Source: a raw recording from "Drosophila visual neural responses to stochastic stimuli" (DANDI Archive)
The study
The authors altered ion channel expression in single neuron types of the fly motion-detection circuit and asked how the timing of these inputs sets the speed tuning of motion detection. Mi1 is an excitatory medulla input to the direction-selective T4 cells, which respond to moving light edges.

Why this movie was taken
It is one of many recordings of Mi1, from control flies and from flies expressing the bacterial sodium channel NaChBac in Mi1. This living female is a NaChBac fly (Mi1_ArcLD_NaChBac). One panel shows two-photon fluorescence (930 nm excitation) of the voltage indicator ArcLight, which dims slightly on depolarisation. Visual stimuli were used in the session, but what was shown during this clip is not stored. The clip runs 0 to 59.69 s in 195 frames, each the average of 4 raw frames (about 0.31 s at the stated 13 Hz; a series header says 3 Hz, taken to be an error). Averaging hides fast signals, and voltage changes may be too small to see. Stripes or uniform flicker are probably stray stimulus light. Stored frames appear motion-corrected, so jumps or black margins may occur; bleaching is uncorrected. Contrast is fixed within this movie; scale and orientation are unknown, and the bright bands are not named.

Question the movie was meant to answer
How does the membrane voltage of Mi1 neurons expressing NaChBac behave over time during visual stimulation?

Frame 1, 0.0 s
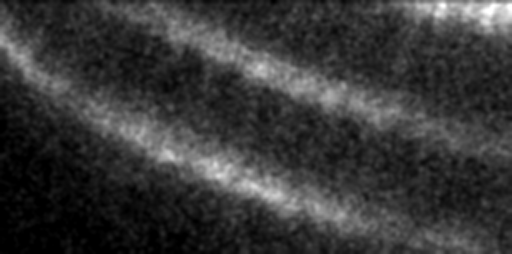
Mi1 neurons, about one per visual column, stand side by side in the living fly's medulla, and ArcLight in their membranes shows where their branches gather. Their arbors spread at set depths, known from other work to be mainly layers M1, M5 and M9/10, so neighbouring cells line up into continuous bands. Two curved, parallel bands and part of a brighter third fit this plan. The dim stretches between them probably contain the thin neurites linking each cell's arbors, with too little labelled membrane to resolve. Which band is which layer cannot be settled here, though the darkness beyond the lowest band suggests an edge of the labelled neuropil.

Mi1 normally depolarises when light increases: L1 input releases it from inhibition, and it excites T4 dendrites through acetylcholine. NaChBac adds a voltage-gated, slowly inactivating sodium current that could amplify or prolong depolarisation, altering the timing of T4's input. The experiment asks how this changes Mi1 voltage.

At this moment the arbors provide only a baseline. Their patchiness probably reflects membrane density, indicator level and photon noise, so one frame cannot tell resting from depolarised cells. A depolarisation should appear later as slight dimming within a band, if it outlasts the averaging.

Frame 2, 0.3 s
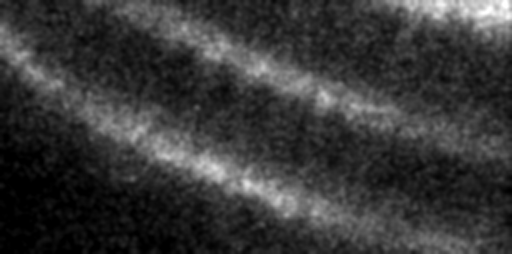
The Mi1 arbors show no voltage response that can be separated from noise over this first 0.3 s. Both complete bands keep about the same overall brightness and depth, and the small patches that brighten or fade along them are scattered among neighbouring columns. A light-driven depolarisation shared across columns should instead dim a stretch of band together.

The brightest arbor layer, at the edge of the field, now shows a little more of its extent, while patches in the other two bands shift slightly along their length. Because all the layers are affected, a small movement of the living brain, from breathing, muscle activity or pulsation, probably explains this better than a change in Mi1 membrane potential.

This does not show that the cells are silent. ArcLight changes only slightly with voltage, and a brief depolarisation would be diluted by averaging. A slow, NaChBac-prolonged one might survive averaging, but would have to persist across several frames to be convincing.

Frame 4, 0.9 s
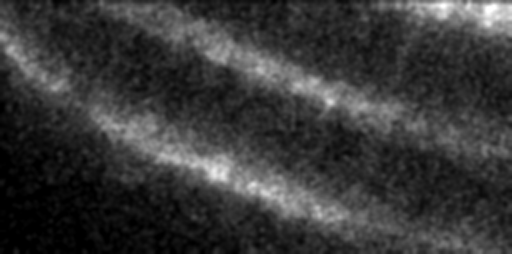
The Mi1 arbors still show no sustained, shared voltage change. Both complete arbor layers stay about as bright as before, and the brightest patches in each are displaced slightly in the same direction along their layers. Depolarisation has no reason to displace membrane, so residual movement of the brain, or imperfect correction of it, explains this best.

A short dim gap between neighbouring arbors in the lowest layer is more distinct now. It was already faintly present at 0.3 s and is only about as large as the frame-to-frame patchiness, so it probably marks sparse labelling or a slight change in which membrane lies in focus. A column depolarising alone could look similar, but that dimming should recur in the same cell's other arbors, and individual cells cannot be traced between layers here.

A large NaChBac-driven plateau lasting most of this half second across many columns therefore looks unlikely, whereas small or brief depolarisations remain possible.

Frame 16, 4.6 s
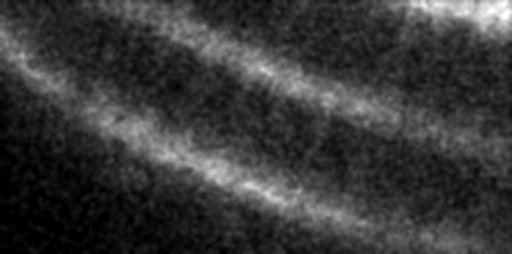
The Mi1 arbors show no lasting depolarisation in these 3.7 s, but their ArcLight signal is not perfectly flat. Both complete layers brighten together by about 4% around 2.5 s and lie about 3% below their average at 4.6 s. Each excursion is brief, and each could be a small shared voltage change: dimming in the direction of depolarisation, brightening in that of hyperpolarisation. The 4.6 s dip coincides with a small displacement of the brain, so movement is an equally good explanation. Individual patches otherwise brighten and fade without a common order across columns.

Some of the patchiness is now better explained as anatomy. A bright spot on the lower margin of the middle layer returns repeatedly in nearly the same place, probably a dense knot of labelled branches. The gap in the lowest layer softens and reappears without moving away, which favours sparse labelling over a column depolarising. Taken together, the samples so far also show thin parallel strands crossing the dim stretches between layers, as expected of the neurites that link each Mi1 cell's arbors.

NaChBac often produces plateaus longer than 100 ms in other neurons (PMC12487611), so one or two averages could contain one. A constant depolarisation present from the start would be invisible here, because it would simply set the baseline.

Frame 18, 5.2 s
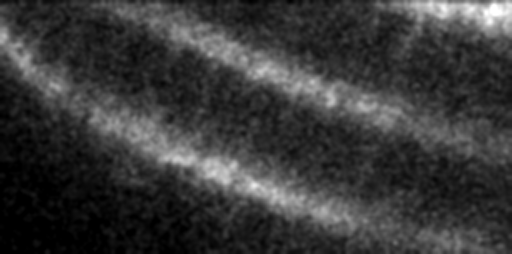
The Mi1 arbors brighten over this 0.6 s: the middle layer gains about 7% of its ArcLight signal, the lowest layer about 4% and the edge layer about 3%, as all recover from the dip at 4.6 s. A brief shared depolarisation that ends could do this, because ArcLight brightens as the membrane repolarises. The brain also slides back by a small amount over the same averages, however, so a changed sampling of membrane is at least as likely. The middle layer ends above its usual level while the lowest only returns to it, which fits poorly with one voltage change shared by whole cells.

The dense knot on the lower margin of the middle layer persists in every sample, supporting its reading as fixed anatomy. In the lowest layer, the narrow gap between two bright clusters also persists, as sparse labelling would.

A faint strand running from the edge layer toward the middle layer is clearer at 5.2 s than before. It also appears when the earlier samples are combined, so it is a process that was already there, probably a Mi1 neurite linking arbors at different depths. Its variation between single averages is mostly noise and is not evidence of a voltage response.

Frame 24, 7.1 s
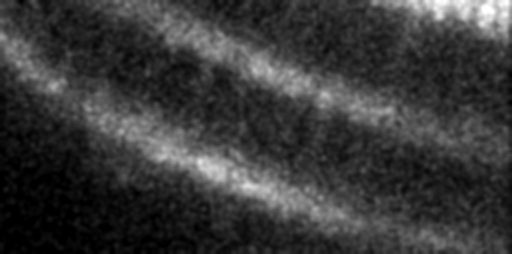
The Mi1 arbors still show no shared voltage change that lasts over these 1.9 s. The middle layer falls from its high at 5.2 s to about 3% below average at 5.8 s and is above average again by 6.8 s, while the lowest layer stays within about 1% of its own average. A depolarisation of whole Mi1 cells should dim both, so noise and small changes in the sampled membrane are the likelier cause.

The clearest change comes at the end, when the brain is displaced relative to the scan. The middle layer's dense knot, the bright clusters of the lowest layer and the brightest spot of the edge layer all shift the same way by a similar small amount, while more of the sloping edge layer enters view. A common shift across three depths points to whole-tissue movement, probably muscular or respiratory, and its correction; the fine striping in the edge layer probably comes from the same process, not from Mi1. Both layers dip slightly in that displaced sample.

The faint strand from the edge layer is weak in several single averages but keeps its place when they are combined, which supports a fixed linking neurite. Small, brief or column-restricted depolarisations remain possible.

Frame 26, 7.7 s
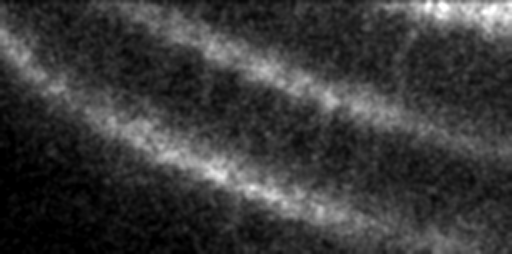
The Mi1 arbors still show no shared voltage change. Both complete layers return to their usual ArcLight brightness over these 0.6 s, and the patches that brighten or fade do so without a common order across columns. The middle layer's dense knot and the lowest layer's bright clusters are displaced back by several times their usual jitter, and the edge layer loses its striping and shows slightly less of its depth. The brain is probably settling after the movement at 7.1 s.

A thin strand leaves the edge layer and curves toward the middle layer, faint at 7.4 s and much clearer at 7.7 s. It lies where the earlier samples placed it, so it is probably a Mi1 neurite linking arbors at different depths. Photon noise and a small focus change could reveal it while both layers stay equally bright. Its brightening is therefore weak evidence for hyperpolarisation, although that would also raise ArcLight signal.

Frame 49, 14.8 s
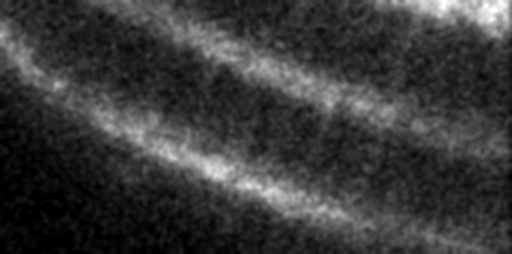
The Mi1 arbors show no sustained, shared dimming of ArcLight over these 7.1 s, so a strong depolarisation lasting much of the interval is unlikely. The largest joint dip, at 12.3 s, is only about 2.5% in each complete layer and lasts a single average. The lowest layer's clusters blur together around 11-12 s and separate again by 14.8 s, without a lasting loss of signal, which fits small movements and noise better than voltage.

The edge layer shows a little more of its depth in some samples, such as 12.3, 13.5 and 14.8 s, and less in those between. Across all the averages its visible depth does not change lastingly. The brain therefore seems to wobble about one position, and motion correction leaves a thin dark margin at the side of the field when it is displaced. More membrane in view could pass for the brightening of hyperpolarisation, but the other layers do not brighten with it.

The curved strand from the edge layer keeps its place throughout when the samples are combined, with companion strands running parallel to it. A row of parallel processes crossing between layers is what one Mi1 neurite per column should produce.

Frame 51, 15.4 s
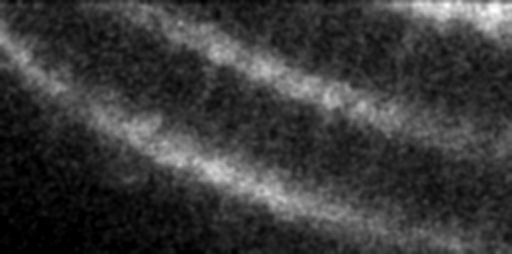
The Mi1 arbors in the lowest layer lose some peak ArcLight signal over these 0.6 s, but a change in the tissue being sampled explains this better than depolarisation. The bright clusters soften at 15.1 s and merge further by 15.4 s, and the layer looks broader and more diffuse, especially along the stretch beyond the brightest cluster. Voltage should dim the membrane without spreading it out, whereas a slight tilt or focus shift would do both.

The middle layer keeps its brightness, and its dense knot remains in place. If whole Mi1 cells had depolarised, their arbors there would probably dim too, although matching columns cannot be traced. A dark margin now cuts along the edge layer's side of the field, so the brain has probably moved again and been realigned. A local voltage contribution in the lowest layer cannot be excluded, but two samples are too few to support one.

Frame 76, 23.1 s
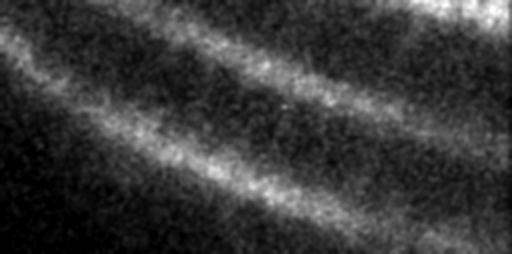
The Mi1 arbors hold a steady baseline over these 7.7 s, with no shared dimming of ArcLight that persists along either complete layer. The lowest layer falls about 4.5% at 19.4 s and the middle layer about 4% in the following average, but each recovers at once and they do not overlap fully. A depolarisation of whole Mi1 cells should reach both depths together at this time resolution, so movement or noise is more likely.

The lowest layer's clusters, blurred at 15.4 s, are distinct by 17.8 s, lose contrast again at 18.2 s and around 21-22 s, and sharpen between. This reversibility favours focus change and noise over a lasting depolarisation. The middle layer's dense knot stays in place throughout, so the same tissue remains in view.

The edge layer varies in how much of its depth is seen, and a dark margin beside it returns at 19.1 and 23.1 s, so small brain movements and their correction probably continue. The strand leaving this layer keeps its usual place, again consistent with a linking neurite.

Because every 0.3 s average was compared here, a strong NaChBac-prolonged response shared across columns could hide only if it were much shorter than one average or only a few percent in size.

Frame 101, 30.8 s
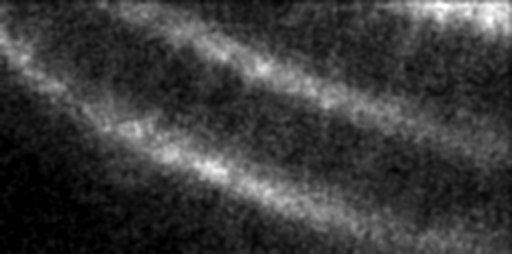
The Mi1 arbors show their best candidate so far for a brief shared depolarisation at 26.2-26.5 s. The middle layer dims by about 4% and the lowest by 2-3% in two consecutive averages, with no sideways displacement larger than usual, and both are back by 26.8 s. A NaChBac-prolonged depolarisation of about half a second would look like this. The edge layer barely dims, however, while the dim space between layers also darkens, so a slight focus change could do it too. One event just beyond the usual scatter cannot decide between them.

Otherwise both layers hold their baseline, with no stretch dimming and staying dim. The brightest cluster of the lowest layer recurs in nearly the same place throughout, so it is probably a fixed patch of dense or strongly labelled branches. The stretch just beyond it is softer at 30.8 s, but only for one average. The middle layer's dense knot softens around 25.5 s and returns. The curved strand from the edge layer keeps its usual place, again fitting a fixed neurite.

Halfway through the clip the layers are about 2% brighter than at the start. Bleaching is therefore too weak to show as a net loss. A slow focus drift or a gradual hyperpolarisation could each produce such a rise.

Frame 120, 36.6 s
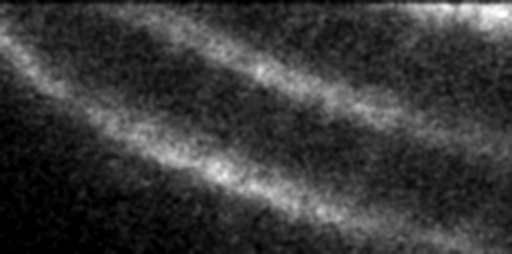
The Mi1 arbors hold a steady ArcLight baseline over these 5.8 s, with no stretch of either complete layer dimming and staying dim. The largest shared change comes at 32.6 s, when all three layers lie 2-3% below their usual level. Both complete layers are back near it in the next average, so it is either a very brief depolarisation or a small change in the sampled tissue.

The stretch of the lowest layer that had softened at 30.8 s is bright again by 31.1 s and then varies from average to average, so that softening was probably noise or a focus change rather than the start of a depolarisation. The layer's brightest cluster spreads and loses contrast at 31.7 and 35.7 s but regains it afterwards, supporting fixed, densely labelled branches.

Farther along the middle layer, a stretch is brighter at 36.6 s than at 30.8 s. Hyperpolarisation could do this, but the same stretch was also bright at 31.7 s and weaker in between, so it is no larger than the usual fluctuation. A dark margin beside the edge layer returns at the end as the layer shows less of its depth, so the brain has probably moved slightly again. With consecutive averages compared, only changes of a few percent, or much shorter than 0.3 s, could be missed.

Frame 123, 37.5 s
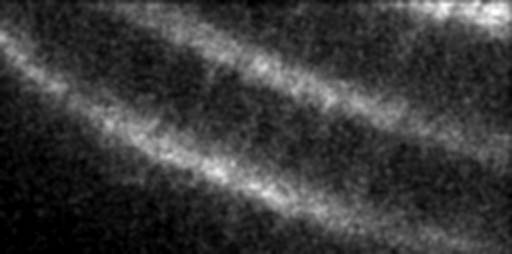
The Mi1 arbors show no shared voltage change over this 0.9 s, and here the consecutive averages leave less room for a response to slip between samples. Neither complete layer dims together across two successive averages, so a strong NaChBac-prolonged depolarisation lasting more than about half a second is unlikely in this interval.

The lowest layer's second cluster, next to its brightest one, stands out at 36.9 s, softens at 37.2 s and sharpens again by 37.5 s. The middle layer's bright patches also soften at 37.2 s and partly recover. A brief depolarisation shared by both layers could do this, but the softening is no larger than earlier focus-related blurring and lasts a single average. The dark margin beside the edge layer disappears at the same time, so a small brain movement and its correction are the likelier cause.

The strand leaving the edge layer shows only faintly, adding little to its reading as a linking neurite.

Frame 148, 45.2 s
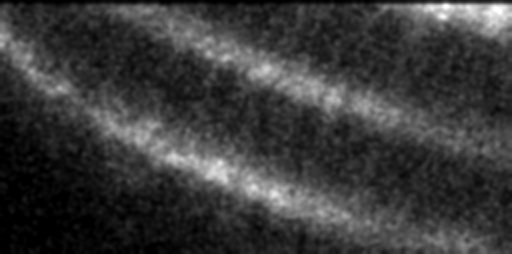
The Mi1 arbors still hold a steady ArcLight baseline over these 7.7 s, with neither complete layer dimming and staying dim, so a strong multi-second depolarisation starting here is unlikely. At 44.3 s the lowest layer lies about 4% and the middle layer about 2% below their usual level for a single average. The edge layer is about 5% brighter in the same average, which a depolarisation of whole Mi1 cells should not produce, so a small tissue movement is the likelier cause. In the lowest layer, the second cluster loses contrast around 41-43 s and is distinct again by 45.2 s, while its brighter neighbour stays in place.

At 41.2 s the middle layer's dense knot shows a short spur pointing toward the lowest layer, gone by 42.8 s. Combined over many samples, a thin strand leaves the knot at this same place and runs toward the lowest layer, so the spur is probably the start of a fixed Mi1 neurite that noise or focus shows more clearly in some averages. The edge layer is striped in the same sample, much as at 7.1 s, so scan-time movement may have exaggerated it.

The strand from the edge layer keeps its place too. A dark margin appears at the side of the field at 43.1 s and beside the edge layer from 43.7 s onward in several averages, so the brain's displacements are now larger or differently corrected.

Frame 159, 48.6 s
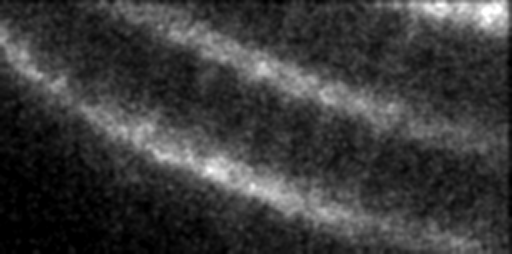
The Mi1 arbors still show no shared voltage change over these 3.4 s. Neither complete layer dims along a stretch in successive samples, and with samples 0.3 to 0.6 s apart, a strong NaChBac-prolonged depolarisation lasting about a second or more is unlikely here. Weaker or briefer ones remain possible.

The lowest layer's second cluster looks like two neighbouring bright spots at 45.2 s. The farther spot is weak at 47.4 s, visible again at 48.0 s and weak at 48.6 s, while the nearer one and the brightest cluster persist. One column depolarising could dim a single spot, but such flicker without a lasting trend is better explained by noise and slight focus change.

By 48.6 s the brightest cluster and the middle layer's knot are displaced slightly the same way, and a dark margin returns beside the edge layer, so the brain has probably moved again. The strand from that layer shows faintly at 46.5 and 48.0 s, consistent with a fixed neurite.

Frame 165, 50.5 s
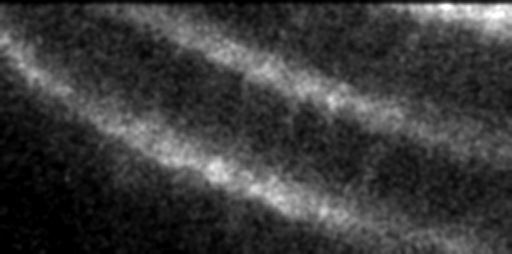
The Mi1 arbors show no shared dimming over these 1.9 s. Across the consecutive averages neither complete layer falls more than about 1% below its usual level together with the other, so a strong NaChBac-prolonged depolarisation lasting more than about half a second is unlikely. At 48.9 s both layers are instead about 3% brighter for one average, the direction of hyperpolarisation, though a dark margin at the side of the field in the same average points to movement. Weak or brief responses would still be diluted.

The lowest layer's brightest cluster persists throughout, while its neighbours blur at 48.9 s and separate again. In the middle layer, the dense knot loses contrast as a spot farther along becomes the brighter one by 50.2 s. Opposite changes a few columns apart could reflect local voltage, but they are within the usual flicker and focus variation.

At 50.5 s the tissue is displaced and the dark margin widens beside the edge layer. Faint strands leave the middle layer toward the lowest one. Such strands hold their places when samples are combined, so these are probably fixed Mi1 neurites linking the two arbors, not a product of the movement.

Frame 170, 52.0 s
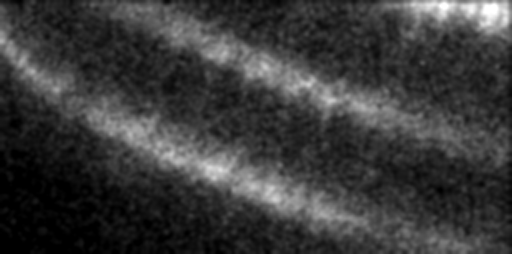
The Mi1 arbors show no shared depolarisation over these 1.5 s of consecutive averages. The largest change runs the other way: at 50.8 s the lowest layer is about 4% and the middle layer about 2% brighter than usual, for a single average. A brief hyperpolarisation would do this, but the brain is still displaced in that average, so altered sampling of membrane is as likely. The lowest layer's second cluster is sharp at 51.4 s, then softer at 51.7 and 52.0 s, and the layer falls about 3% below its usual level at 52.0 s, but the middle layer does not dim with it. The edge layer shows more of its depth as the dark margin disappears, so the brain has probably moved back. A weak, local depolarisation cannot be excluded.

The faint strands seen at 50.5 s mostly fade in single averages. A short spur below the middle layer's dense knot shows at 50.8 s and again at 52.0 s, pointing toward the lowest layer from the same place as at 41.2 s. This recurrence fits a fixed Mi1 neurite.

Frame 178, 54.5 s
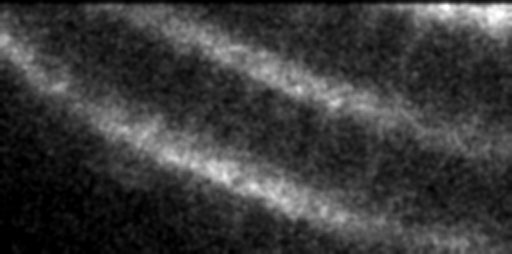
The Mi1 arbors show no shared voltage change over these 2.5 s. The two complete layers together never fall more than about 1.5% below their usual ArcLight level, and neither dims along a stretch and stays dim, so a strong NaChBac-prolonged depolarisation shared across columns is unlikely here.

The lowest layer's brightest cluster is compact through 53.5 s, then spreads along the layer at 54.2 and 54.5 s while its neighbours stay bright. Depolarisation should dim membrane rather than redistribute its signal, so a slight focus change or noise is likelier. The edge layer shows less of its depth at 52.9 and 54.5 s as the dark margin returns, which fits continuing brain movement.

The spur below the middle layer's knot is not distinct at 54.5 s, but so thin a process is near the noise in any single average, so its absence does not count against a fixed neurite. The strand from the edge layer keeps its usual place, and a fine line appears where the middle layer thins. That line could be another neurite, but a single average cannot separate it from noise.

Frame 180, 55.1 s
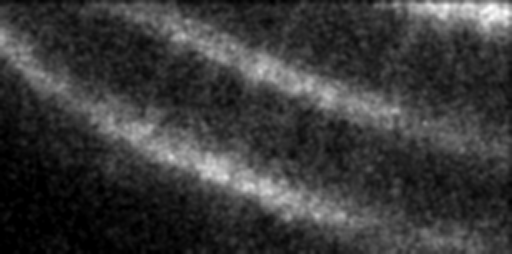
The Mi1 arbors show no shared voltage change over these 0.6 s of consecutive averages: both complete layers stay within about 2% of their usual ArcLight brightness, so there is no sign of a strong NaChBac-prolonged depolarisation starting here.

The lowest layer's brightest cluster, spread out at 54.5 s, is compact again by 55.1 s, and its neighbour stands out beside it. This quick recovery supports the reading as focus change or noise. The bright structures shift slightly in the same direction as the dark margin beside the edge layer shrinks, so the brain is probably settling back after its last displacement.

At 54.8 s the middle layer's dense knot stretches toward the lowest layer as a short spur, then rounds off again by 55.1 s. It returns at the same place as at 41.2, 50.8 and 52.0 s, where samples combined over longer stretches show a continuous thin strand, so a fixed Mi1 neurite is the best explanation. The fine line where the middle layer thins is no longer distinct at 55.1 s, leaving it unconfirmed as a neurite.

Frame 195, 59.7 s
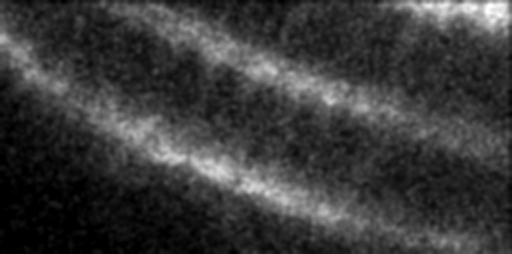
The Mi1 arbors end the clip with no shared, lasting dimming of ArcLight. The lowest layer runs about 2% below its usual level from 57.8 to 58.5 s, and the middle layer hardly follows, so this is weak evidence for depolarisation. The strand from the edge layer shows clearly at 59.1 s in its usual place, supporting a fixed neurite that links Mi1 arbors.

Over the whole minute, both complete layers have grown about 4% brighter, so bleaching was outweighed by something else, perhaps focus drift or a slow hyperpolarisation. Around that trend, the ArcLight-labelled arbors vary by only about 1.3% between averages. The only dip covering both layers for two averages was at 26.2-26.5 s, about 4%.

This flatness is informative. In three control clips from the same dataset, averaged the same way, Mi1 signal rises and falls by about 4-6% (standard deviation), often for a second or so and in all columns together, as a shared voltage signal should. Two other NaChBac clips are as quiet as this one. Slow voltage swings therefore seem much reduced in these NaChBac Mi1 cells, or too fast to survive averaging. The stimulus is unknown and the controls show other arbors with clearer structure, so the cause remains open. Fast, small or constant depolarisations remain untested.

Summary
Mi1 neurons repeat across the medulla's columns and spread branches at fixed depths (M1, M5 and M9/10 in other work, PMC5991427), so their ArcLight-labelled membranes form layers. Mi1 depolarises to light increments (PMC6845231) and excites T4. NaChBac could amplify or prolong that depolarisation, which ArcLight would report as dimming.

Two complete layers and part of a brighter third keep nearly constant signal. From 0.0 to 59.7 s both complete layers brighten slowly by about 4%, so no net bleaching shows; focus drift or slow hyperpolarisation could explain the rise. Around that trend they vary by only about 1.3% between averages. The one dip covering both layers for two averages, about 4% at 26.2-26.5 s, is a candidate brief depolarisation, but a focus change could cause it. Single-average dips at 4.6 and 32.6 s are smaller. The lowest layer's brightest cluster and the middle layer's dense knot stay in place, so they are probably fixed anatomy. The lowest layer's blurring at 15.4 and 18.2 s reverses and fits focus change. Common displacements, as at 7.1 and 50.5 s, are brain motion. Thin parallel strands cross both dim spaces throughout, including the one from the edge layer and the spur below the knot. They are probably the neurites linking each Mi1 cell's arbors.

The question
The movie answers in part. NaChBac-expressing Mi1 neurons show no strong depolarisation shared across columns and lasting a second or more, and at most one weak candidate of about half a second. The averaging does not make all voltage signals invisible: in three control clips of the same dataset, Mi1 signal swings by about 4-6% (standard deviation), often for a second or so and across the whole labelled field, whereas this clip and two other NaChBac clips vary by 1.3-1.7%. Slow voltage swings therefore appear much smaller in the NaChBac flies, opposite to a simple prolonging effect. NaChBac might shunt or silence Mi1, as it lowers excitability in Kenyon cells (PMC12487611), or make responses brief enough to average out. Without the stimulus record, and with different arbors and sharpness in the control images, the cause is undecided. A constant depolarisation would simply set the baseline.

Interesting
1. The controls' slow, shared Mi1 fluctuations are nearly absent in all three NaChBac clips. Confidence in the difference is good, in NaChBac as its cause moderate. Matching layer, expression and stimulus, then comparing unaveraged traces, would test it.

2. Faint fibres continue beyond the lowest layer. They could run to Mi1 cell bodies, which would make the lowest layer M1, the middle M5 and the bright edge layer M9/10. This is a guess; a depth stack reaching the cell bodies would settle it.

3. The lowest layer has a sharper outer margin and a softer fringe facing the middle layer throughout. Its arbors could occupy two sublayers, or the layer could tilt through the focal plane. Confidence is low to moderate. Single-cell labelling with a fine depth stack would test this.

4. Mi1 signal clusters recur at fixed places within layers. They could mark column centres, dense branches or unequal expression. I am confident they are fixed, but not of their cause. Sparse multicolour labelling, plus mapping each cluster's receptive field, would show whether each belongs to one column.

